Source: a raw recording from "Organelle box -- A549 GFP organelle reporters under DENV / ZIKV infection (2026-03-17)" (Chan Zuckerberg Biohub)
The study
Live A549 human lung adenocarcinoma cells, each well carrying one GFP-tagged organelle marker, were imaged in 3D every 6 hours on a spinning-disk confocal in two uninfected wells, a Dengue-virus-infected well and a Zika-virus-infected well. The collection allows each organelle to be compared with and without infection.

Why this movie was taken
It is one field of uninfected control well A1, one of 18 control fields with this marker; fields of one well may overlap and are not independent replicates. Left: GFP-tagged NPM1, a nucleolus marker, as a maximum projection that may not span the full cell depth, shown reduced in size with gamma 0.7 and fixed contrast; the brightest parts can saturate. Right: label-free phase reconstructed from brightfield, one plane, same field. There are 5 frames, at 0, 6, 12, 18 and 24 h after the first frame; 0.353 µm per pixel. No virus was added to this well; in the infected wells filming began a few hours after virus addition. Cells can move, divide or detach unseen between frames. Bleaching, drift and focus are not corrected. Machine-predicted channels are not shown.

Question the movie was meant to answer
How do the NPM1 signal, the nuclei and the cell layer look over 24 h without infection, as a baseline for the infected wells?

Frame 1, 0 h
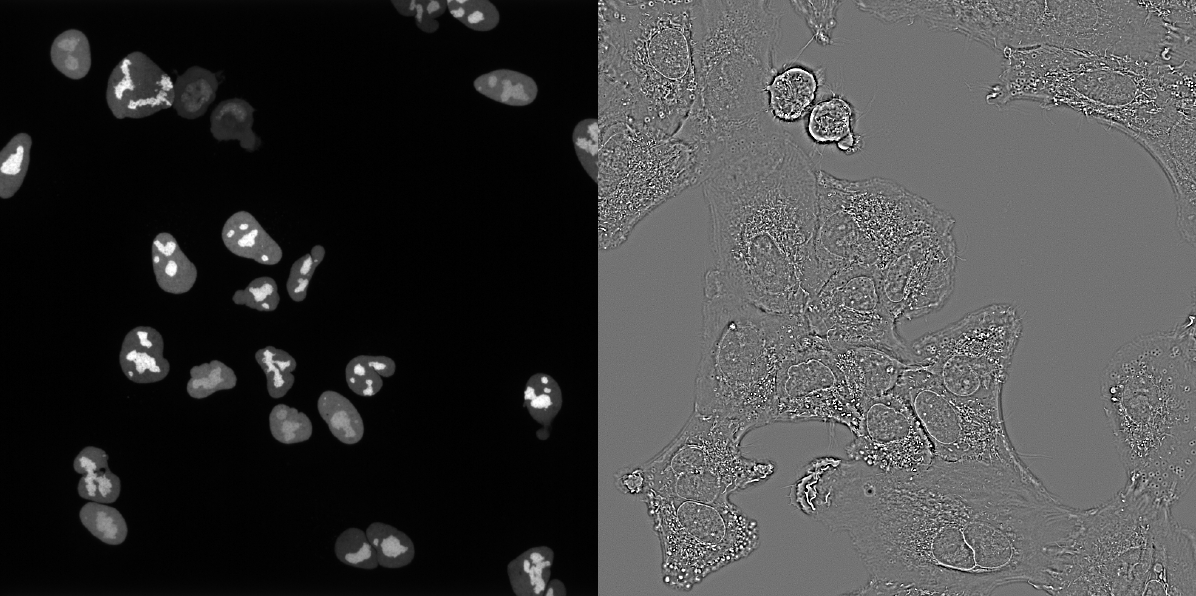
These A549 cells carry GFP-tagged NPM1, an abundant protein that shuttles in and out of the nucleolus. It builds the nucleolus's outer granular component, where pre-ribosomal subunits mature around rDNA transcribed by RNA polymerase I. NPM1 condenses there with rRNA and Arg-rich proteins, while a smaller pool stays in the nucleoplasm. Nucleolar stress typically releases it into the nucleoplasm, so this uninfected well sets the normal range against which Dengue or Zika effects can be judged.

Ribosome production appears organised in most interphase cells: NPM1 fills one to several irregular, sharply bounded nucleoli over a dimmer nucleoplasm. The baseline is already varied. Some nuclei show weak nucleolar enrichment, perhaps from differing tag expression or NPM1 partitioning, and one large nucleus holds long, branching nucleoli. Several nuclei are lobed, pinched or budded, and one flat cell seems to contain two abutting nuclei, plausible in this aneuploid cancer line without any virus.

The cells form spread, granular sheets with open ground to move into. Two adjacent rounded cells of similar size are probably sisters leaving mitosis: NPM1 fills each whole cell faintly and gathers in one mottled, nucleus-sized mass, a disc in one and a crescent in the other. In mitosis NPM1 coats the chromosomes after nucleoli disassemble (PMC4032110). One cell bears a bleb, common in cytokinesis but also in dying cells, so one time point cannot settle it.

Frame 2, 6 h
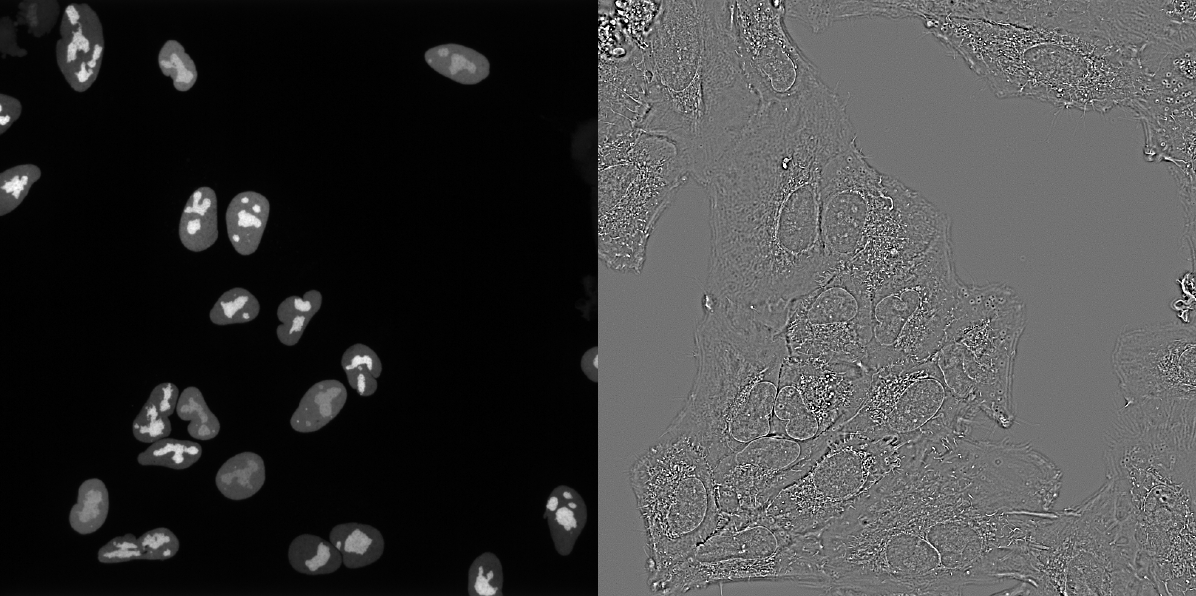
Nucleolar organisation survives six hours of crawling and nuclear reshaping. In the upper part of the central sheet, two neighbouring nuclei draw closer, from about 29 to 17 µm between centres, and change outline, yet each apparently keeps its nucleolar set: one a forked nucleolus plus a rounder one, the other a large body with small satellites. Nucleolar NPM1 exchanges within seconds in U2OS cells (PMC3595268), so this continuity probably reflects stable rDNA anchoring and ongoing ribosome assembly, not fixed molecules.

Several nuclei still show weak NPM1 enrichment, favouring lasting cell-to-cell differences over a brief stress response. Nuclear shape is more labile: one budded nucleus appears smoother while its neighbour remains pinched, perhaps as crowding and cytoskeletal forces change. The abutting pair stays together, supporting a binucleate cell.

Cells rearrange and close the notch in the sheet, an opening of roughly 1,200 µm². The rounded pair has left its position. Two blebbing, dim-NPM1 cells now lie at the nearby corner, one with NPM1 gathered in a bar; they could be that pair displaced, another mitotic pair, or dying cells, because mitosis also disperses and dims NPM1. Very faint NPM1 and refractile fragments at the sheet's right edge are equally unresolved.

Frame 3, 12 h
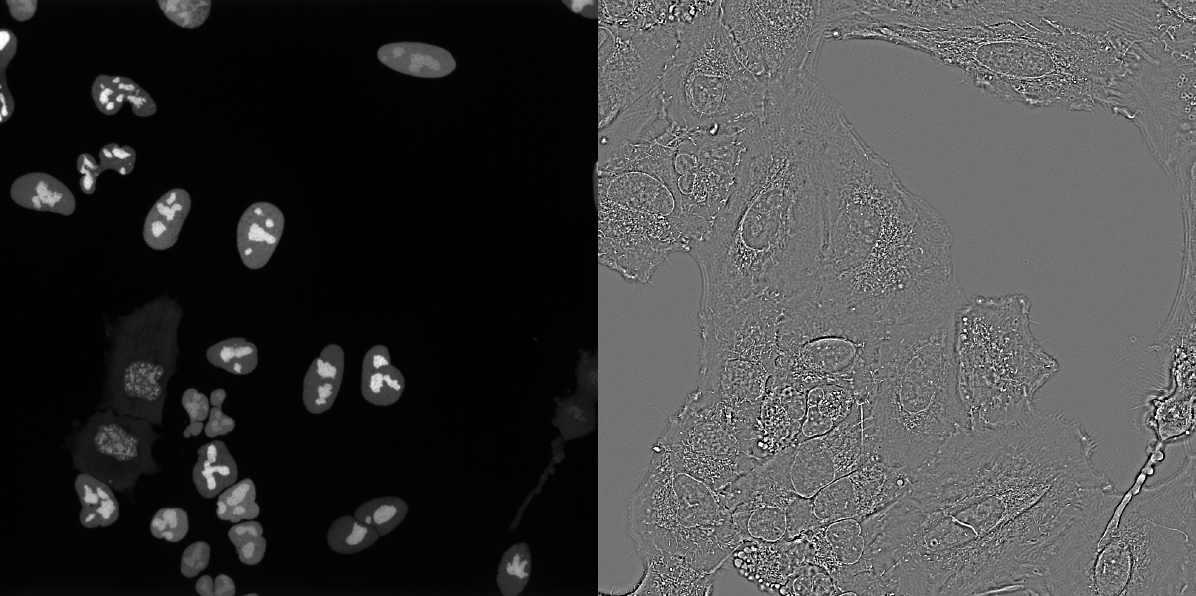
Division now appears as part of this baseline. Two adjacent, spread cells of similar size hold many small NPM1 granules in the nucleus and a faint NPM1 haze throughout the cytoplasm, most likely sister cells in early G1. In other cells, mitosis shuts down Pol I and disperses NPM1; it then returns through prenucleolar bodies, which merge at active rDNA. Nucleolar stress is possible, but the matched pair argues against it.

A second, probably younger pair sits at the right edge: two rounded, blebbing cells joined together, each filled with NPM1 haze around one small cluster of granules. They are most likely finishing cytokinesis, and the beaded process trailing from one is then a retraction fibre; a matched, joined pair makes dying cells less likely.

More small nuclei crowd the lower sheet, and nuclei in view rise from about 25 to 33. Among them, two lobed neighbours with matching weak enrichment are plausibly daughters of a weakly enriched cell whose chromosomes segregated imperfectly; the division itself went unseen. In contrast, the two upper nuclei separate to about 35 µm yet keep their recognisable nucleolar sets, and the abutting pair moves together, still supporting binucleation.

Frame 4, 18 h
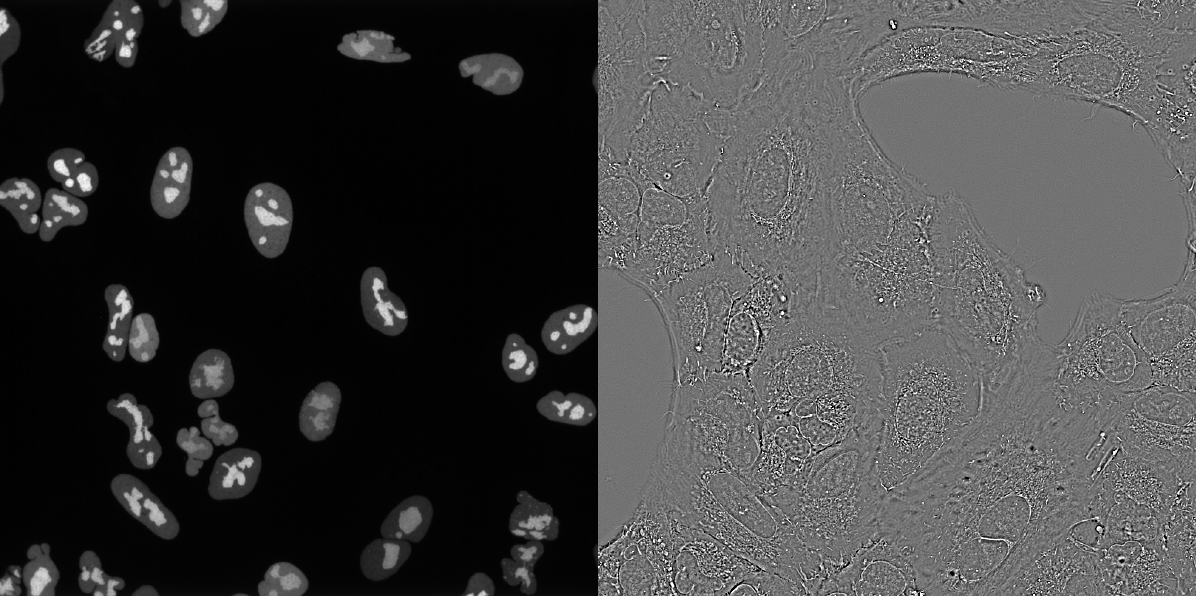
Nucleolar reassembly has probably finished in the 12 h sister pairs. No cell still shows granular nuclear NPM1 with cytoplasmic haze, and nuclei near both former positions hold large, sharply bounded nucleoli. This supports early G1 over lasting stress, although six hours of unseen movement leaves their identities uncertain.

Division probably continues. In the upper sheet, where one weakly enriched nucleus kept the same nucleolar set from 0 to 12 h, two weakly enriched, notched nuclei now lie with different sets; they may be its daughters, though an arrival is possible. Low on the right, two adjacent, deeply lobed nuclei carry scattered small NPM1 foci around larger bodies, suggesting recent, uneven mitotic exit.

Nucleoli also remodel in interphase. A two-lobed nucleus now near the gap's edge probably carried a compact body and a forked one at 12 h; they now form one necked chain, suggesting coalescence, though overlap in projection could mimic it. Two central nuclei hold paler NPM1 with frayed borders. If they are the nearby bright-nucleolus nuclei from 12 h, NPM1 is leaving the nucleoli, perhaps from reduced Pol I activity or approaching mitosis.

The lobed, weakly enriched pair persists, favouring viable nuclear defects over ongoing apoptosis, and the abutting pair remains together. Cells populate the right side, shrinking the gap from about 8,200 to 5,400 µm²; its smooth, concave margin may reflect actomyosin tension.

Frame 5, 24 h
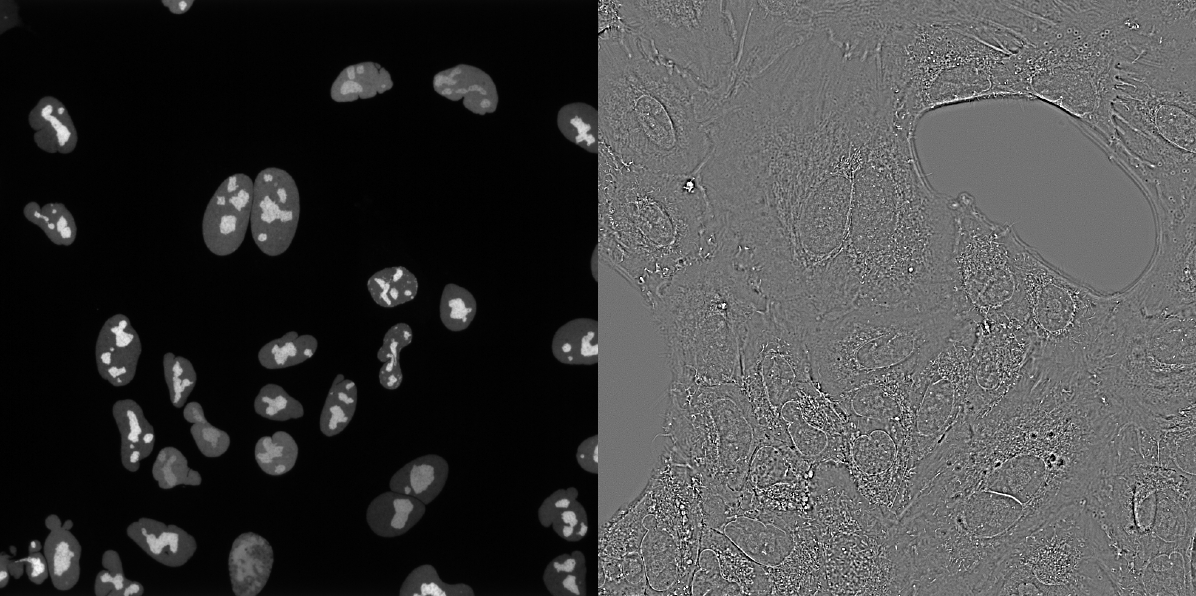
Division probably explains the two pale, frayed nuclei of 18 h. Both are gone, and smaller nuclei now occupy their neighbourhood, three with sharply bounded NPM1 bodies and one weakly enriched. This favours NPM1 leaving nucleoli on the way into mitosis, then reassembling in daughters, over sustained Pol I inhibition, although six unseen hours also allow migration. The two-lobed nucleus at the gap's edge is gone too. Two smaller nuclei lie nearby, both with several nucleoli and many tiny NPM1 foci near the nuclear rim, probably sisters still gathering NPM1 after mitosis. A nucleus low in the field carries mottled NPM1 without compact nucleoli, perhaps starting the same transition; a stressed nucleolus could look similar.

The two upper nuclei meet again, each with a recognisable nucleolar set. Their repeated approach and separation shows that contact alone does not prove binucleation, while the other pair's persistent contact still supports it. The lobed, weakly enriched pair survives, with somewhat smoother outlines.

Cells advance into the right-hand gap, now an enclosed oval of about 3,000 µm² against 5,400 at 18 h, probably through crawling plus rim tension. Thus the uninfected baseline includes probable division, irregular nuclei, variable NPM1 enrichment and gap closure; none alone signals infection.

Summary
NPM1 marks the nucleolar granular component, where ribosomal subunits mature. In U2OS cells it exchanges within seconds (PMC3595268), while rDNA and ongoing rRNA synthesis are thought to hold the structure in place. At 0 h most nuclei hold sharply bounded, irregular nucleoli over a dimmer nucleoplasm, and some enrich NPM1 weakly. Two upper nuclei keep recognisable nucleolar sets from 0 to 24 h while they approach, separate and meet again.

At 12 h two adjacent spread cells carry granular nuclear NPM1 with cytoplasmic haze, and two joined, rounded cells at the right edge look similar but younger; both are probably sister pairs rebuilding nucleoli after mitosis, and neither state remains at 18 h. Further probable divisions follow. Two pale, frayed central nuclei at 18 h give way to several smaller ones at 24 h, and a nucleus at the gap's edge gives way to two with many tiny NPM1 foci, though immigration remains possible. Two rounded cells at 0 h are most likely a mitotic pair. Meanwhile the cells spread, crowd the lower sheet and reduce the right-hand gap from at least 9,700 µm² to an enclosed 3,000 µm² oval.

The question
Partly answered. Without infection, nucleoli stay well organised in most nuclei at all five times, but their shape, number and NPM1 enrichment vary widely. Lobed nuclei recur and an abutting pair persists from 0 to 24 h. Nuclei in view rise from about 25 at 0 and 6 h to 33 at 12 h and 35 to 40 at 18 and 24 h, so most of the increase falls between 6 and 18 h; it includes arrivals. Dispersed or mottled NPM1 appears in a few cells at 0, 6, 12 and 24 h, so it cannot alone indicate infection. In well-enriched nuclei the typical nucleolar signal falls only about 5% over 24 h, with early saturation hiding some loss, while two persisting pairs dim by about a quarter to a third. Six-hour gaps leave division and death rates unknown, and one field cannot represent the well.

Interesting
1. The two upper nuclei enlarge from about 240 and 250 µm² at 0 h to about 400 µm² each at 24 h, without visible division. Their nucleoli and nucleoplasm dim together, with the ratio between them steady near 3.3, so NPM1 is probably spread through a larger or flatter nucleus, or bleached, but not released from nucleoli. They could be sister cells progressing through the cycle in near-synchrony, or cells flattening as they spread. Growth in projected area is clear, its cause uncertain. Test with a FUCCI reporter, DNA content and 3D nuclear volume, imaged every 10 minutes.

2. The abutting pair in one flat cell stays together for 24 h, with closely matched NPM1 in both nuclei that dims in step. This could be a binucleate cell held by a p53-dependent tetraploid arrest, since A549 retains wild-type p53 (PMC6835885). Binucleation is likely, arrest a guess. Test with a membrane marker, p21 staining and EdU.

3. Weak NPM1 enrichment may be inherited. Two small, lobed, weakly enriched nuclei persist from 12 to 24 h, and a single weakly enriched nucleus in the upper sheet appears to give two at 18 h, both irregular. Daughters sharing a segregation error and an inherited NPM1 state would explain both; kinship is moderately likely, the mechanism speculative. Test by lineage tracking, then measure lamins, chromosome content, nascent rRNA and endogenous against tagged NPM1.

